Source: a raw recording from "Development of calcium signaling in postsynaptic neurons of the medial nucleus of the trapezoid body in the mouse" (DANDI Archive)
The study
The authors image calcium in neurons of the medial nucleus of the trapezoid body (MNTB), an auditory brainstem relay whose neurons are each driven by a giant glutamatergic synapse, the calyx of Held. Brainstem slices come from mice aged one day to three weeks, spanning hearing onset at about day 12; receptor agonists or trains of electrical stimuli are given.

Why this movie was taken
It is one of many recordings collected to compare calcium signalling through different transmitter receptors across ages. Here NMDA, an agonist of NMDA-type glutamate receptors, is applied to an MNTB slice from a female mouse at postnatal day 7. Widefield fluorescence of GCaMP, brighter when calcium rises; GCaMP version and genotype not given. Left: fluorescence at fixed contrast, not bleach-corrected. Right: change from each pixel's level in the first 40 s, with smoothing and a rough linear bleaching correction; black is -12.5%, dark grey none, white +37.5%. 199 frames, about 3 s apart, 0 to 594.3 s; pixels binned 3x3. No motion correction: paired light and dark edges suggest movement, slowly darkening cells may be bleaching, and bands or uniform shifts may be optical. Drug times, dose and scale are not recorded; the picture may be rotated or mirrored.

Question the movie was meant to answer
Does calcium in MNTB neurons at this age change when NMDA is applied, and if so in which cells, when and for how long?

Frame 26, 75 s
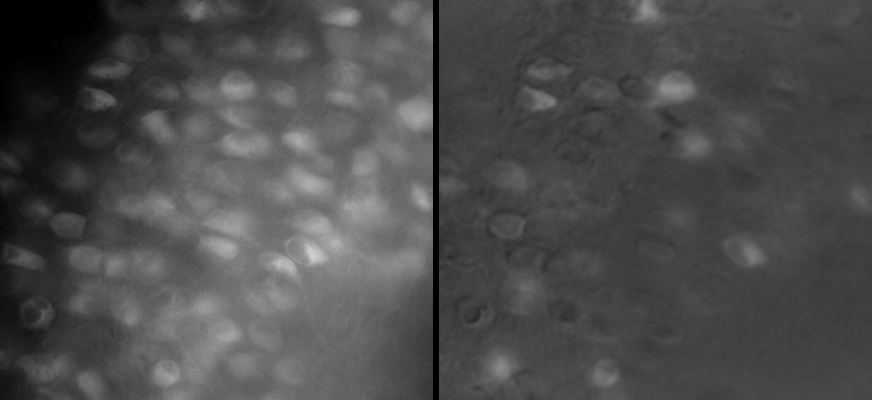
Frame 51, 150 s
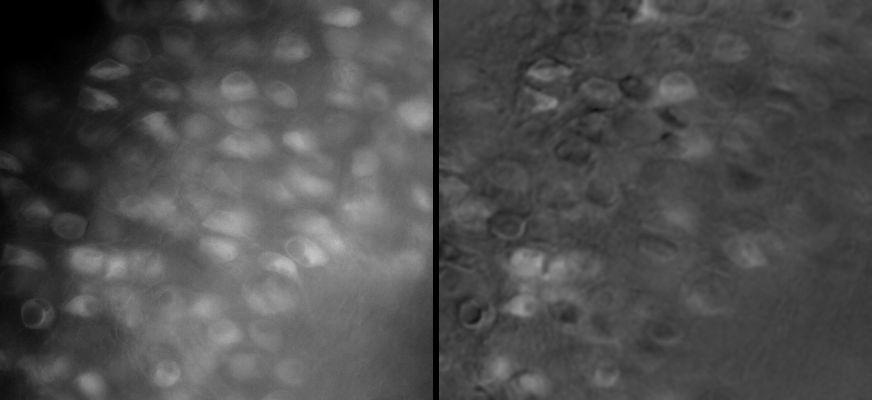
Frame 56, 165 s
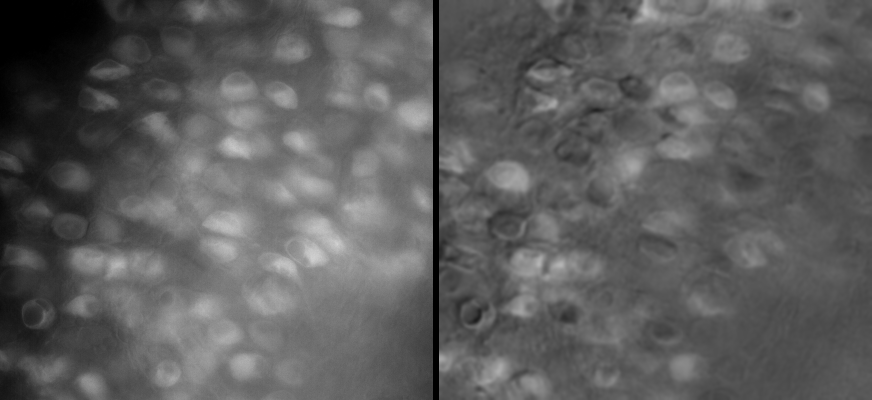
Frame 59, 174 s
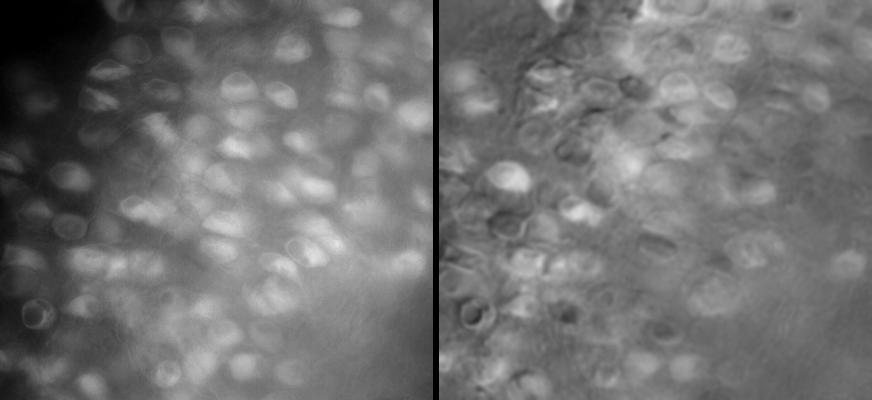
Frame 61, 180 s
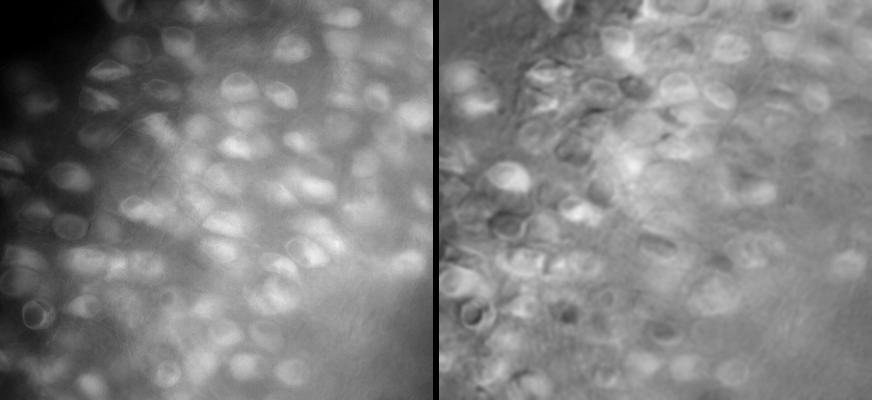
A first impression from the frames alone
Early responders mostly hold calcium for over a minute before the general wave. Seen: single somata brighten from about 33 to 75 s, and most are still raised at 150 s, while many neighbours stay flat. Established: spontaneous activity in immature auditory neurons usually comes as bursts with decaying calcium signals, so plateaus lasting a minute or more are unusual. Inference: these could be a subset with weak magnesium block, high NMDA receptor number or a depolarized resting potential, held on a plateau by the first traces of NMDA. They could also be cells stressed by slicing that clear calcium poorly. The two transient early cells may belong to a different class.

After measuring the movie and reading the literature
Few neurons hold raised calcium before NMDA wave
In one slice of young mouse hearing brainstem, nine scattered nerve cells raised their calcium one by one before a drug response swept the whole group, and seven of the nine kept it raised for over a minute, for reasons this recording cannot settle.

What cannot be settled comes first: the drug time is not recorded, and no vehicle, receptor-blocker, firing-block or viability test accompanies this slice. The timing of a few cells is seen; its cause is not.

In this P7 MNTB slice, nine scattered somata raise calcium abruptly before the general NMDA wave, and seven of nine hold it. They reach 80% of peak at 36-75 s. Sixty seconds later the seven keep 72-92% of it, and 60-96% at 150 s. Two decay below 30%. More cells join between 78 and 153 s, so this is a trickle, not one early group. Drift is smooth. Strong steps exceed every darkening control event (0.07-0.16 against at most 0.045). Holding by itself does not separate signal from artefact, since 5 of 8 weak darkening events hold too. The 56 flat comparison blobs were partly selected as flat.

Could processing have made it? All 199 frames at 3 s were used, binned 3x3 and 8-bit; gamma was undone and checked. Averaging cannot create local steps of 8-11%, but widefield haze dilutes them and blurs depth, and 3 s sampling hides spikes. The other movies keep every second frame.

Was NMDA already there? The bulk response breaks at 159 s here and at 159, 156 and 144 s in three other slices. If timing was shared, the early cells precede the drug by about 100 s. But bulk fluorescence averages depth, and surface cells may meet NMDA first. In one P14 slice single cells step up by 168 s, well before the steepest bulk rise at 246 s, so leading cells can be drug responders. A test of onset rate was biased and borderline (p=0.42 or 0.06) and does not decide.

Recurrence is weak: one held pre-wave cell in each of two of five other movies, at 0.02-0.04; none seen in two; one untestable. In the P14 repeat, other cells jump together at 102 s, which may be drug arrival.

I favour endogenous calcium elevation in single slice neurons (about 50%), through tonic firing or injury, over early NMDA (about 32%). Against simple death, weakly: dark nucleus-like areas, and one transient cell that responds again. The nearest opened work, PMC11232372, describes scattered calcium-loaded neurons in neonatal cortical slices; new here is only watching nine MNTB somata switch on. The source paper averages 8-12 cells, and I found no mention of this; its Fig. 1G was not viewable. A vehicle-only recording with AP5, TTX, a viability dye and logged drug arrival would decide.

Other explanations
(1) Early NMDA on sensitive or superficial cells, about 32%. For: plateaus persist and cells keep joining; 200 uM is far above EC50; staggered recruitment occurs in rec_16244241. Against: leads of about 100-135 s before the bulk break and the similar break times elsewhere; two cells decay before the wave. (2) Injury is one mechanism within the leading account, not separated from tonic firing. For: calcium-loaded neurons in neonatal slices (PMC11232372). Against, weakly: dark nucleus-like areas; one early cell (76,175) falls and then responds again, reaching half its wave at 165 s against control median 177 s. Raw wave increment 0.171 early vs 0.225 controls would fit impaired or already saturated cells, but haze rises equally around them. (3) Blue-light-triggered calcium, about 8%. Onsets before about 27 s are hidden because frames 1-9 set the baseline, so the lack of earlier onsets is not evidence. Against: rec_16244241 shows none. (4) Focus or drift, about 5% for the nine cells, much likelier for weak or slow events. (5) Ordinary synaptic bursts, about 5%: GCaMP6f falls within seconds (established), so one burst cannot make a plateau, but continuous firing sampled every 3 s could.

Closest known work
Nearest opened: PMC11232372 (passages): P8-12 neocortical slices contain scattered GCaMP-filled, calcium-overloaded neurons, commonest near the surface and rising with incubation, which do not join evoked activity. Same: scattered neurons with lasting high calcium in neonatal slices. Differs: cortex, GCaMP6s, counts over hours. Left as new: the recorded moment of switching on, over 9-30 s, in nine MNTB somata of one slice. PMC13679670 (opened, source): same preparation, averaged agonist responses, nothing on early cells found. PMC7016939 (passages): spontaneous neuronal sodium rises of about 9 min in P2-4 hippocampus, stated not to be causally linked to calcium. PMC13711095 (passages): fast and slow GCaMP6f events before drug in adult kisspeptin-neuron slices. PMC5990604 (not opened; abstract): a subset of prehearing cochlear nucleus neurons fires spontaneously in slices.

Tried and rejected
Onset-timing test: sixteen abrupt onsets do not differ from a uniform rate over 0-150 s (KS p=0.42) and are borderline over 24-150 s (p=0.06). It is not used as evidence: seven of sixteen lie at 24-39 s; the list was typed by hand and includes one 33 s rise and omits one abrupt onset at 144 s; the search stopped near 156 s, which undercounts late starters and so hides acceleration. Slow ramps were dropped. Automatic searches found nothing in rec_16244125 although two weak cells are visible, so zeros in hazy or banded movies are weak. Of those two, 207,104 decays (0.018 at 48 s to 0.007 at 120 s) and its rise starts within the baseline. In rec_16244276 three further cells start at 96-102 s; two jump together at 102 s, which may be a shared disturbance or drug arrival, so they are not counted as repeats. rec_16244295 gave 143-209 events from drift and was discarded. A test for occlusion of the wave in plateau cells failed because of haze. No tool calls remained to redo the timing test.

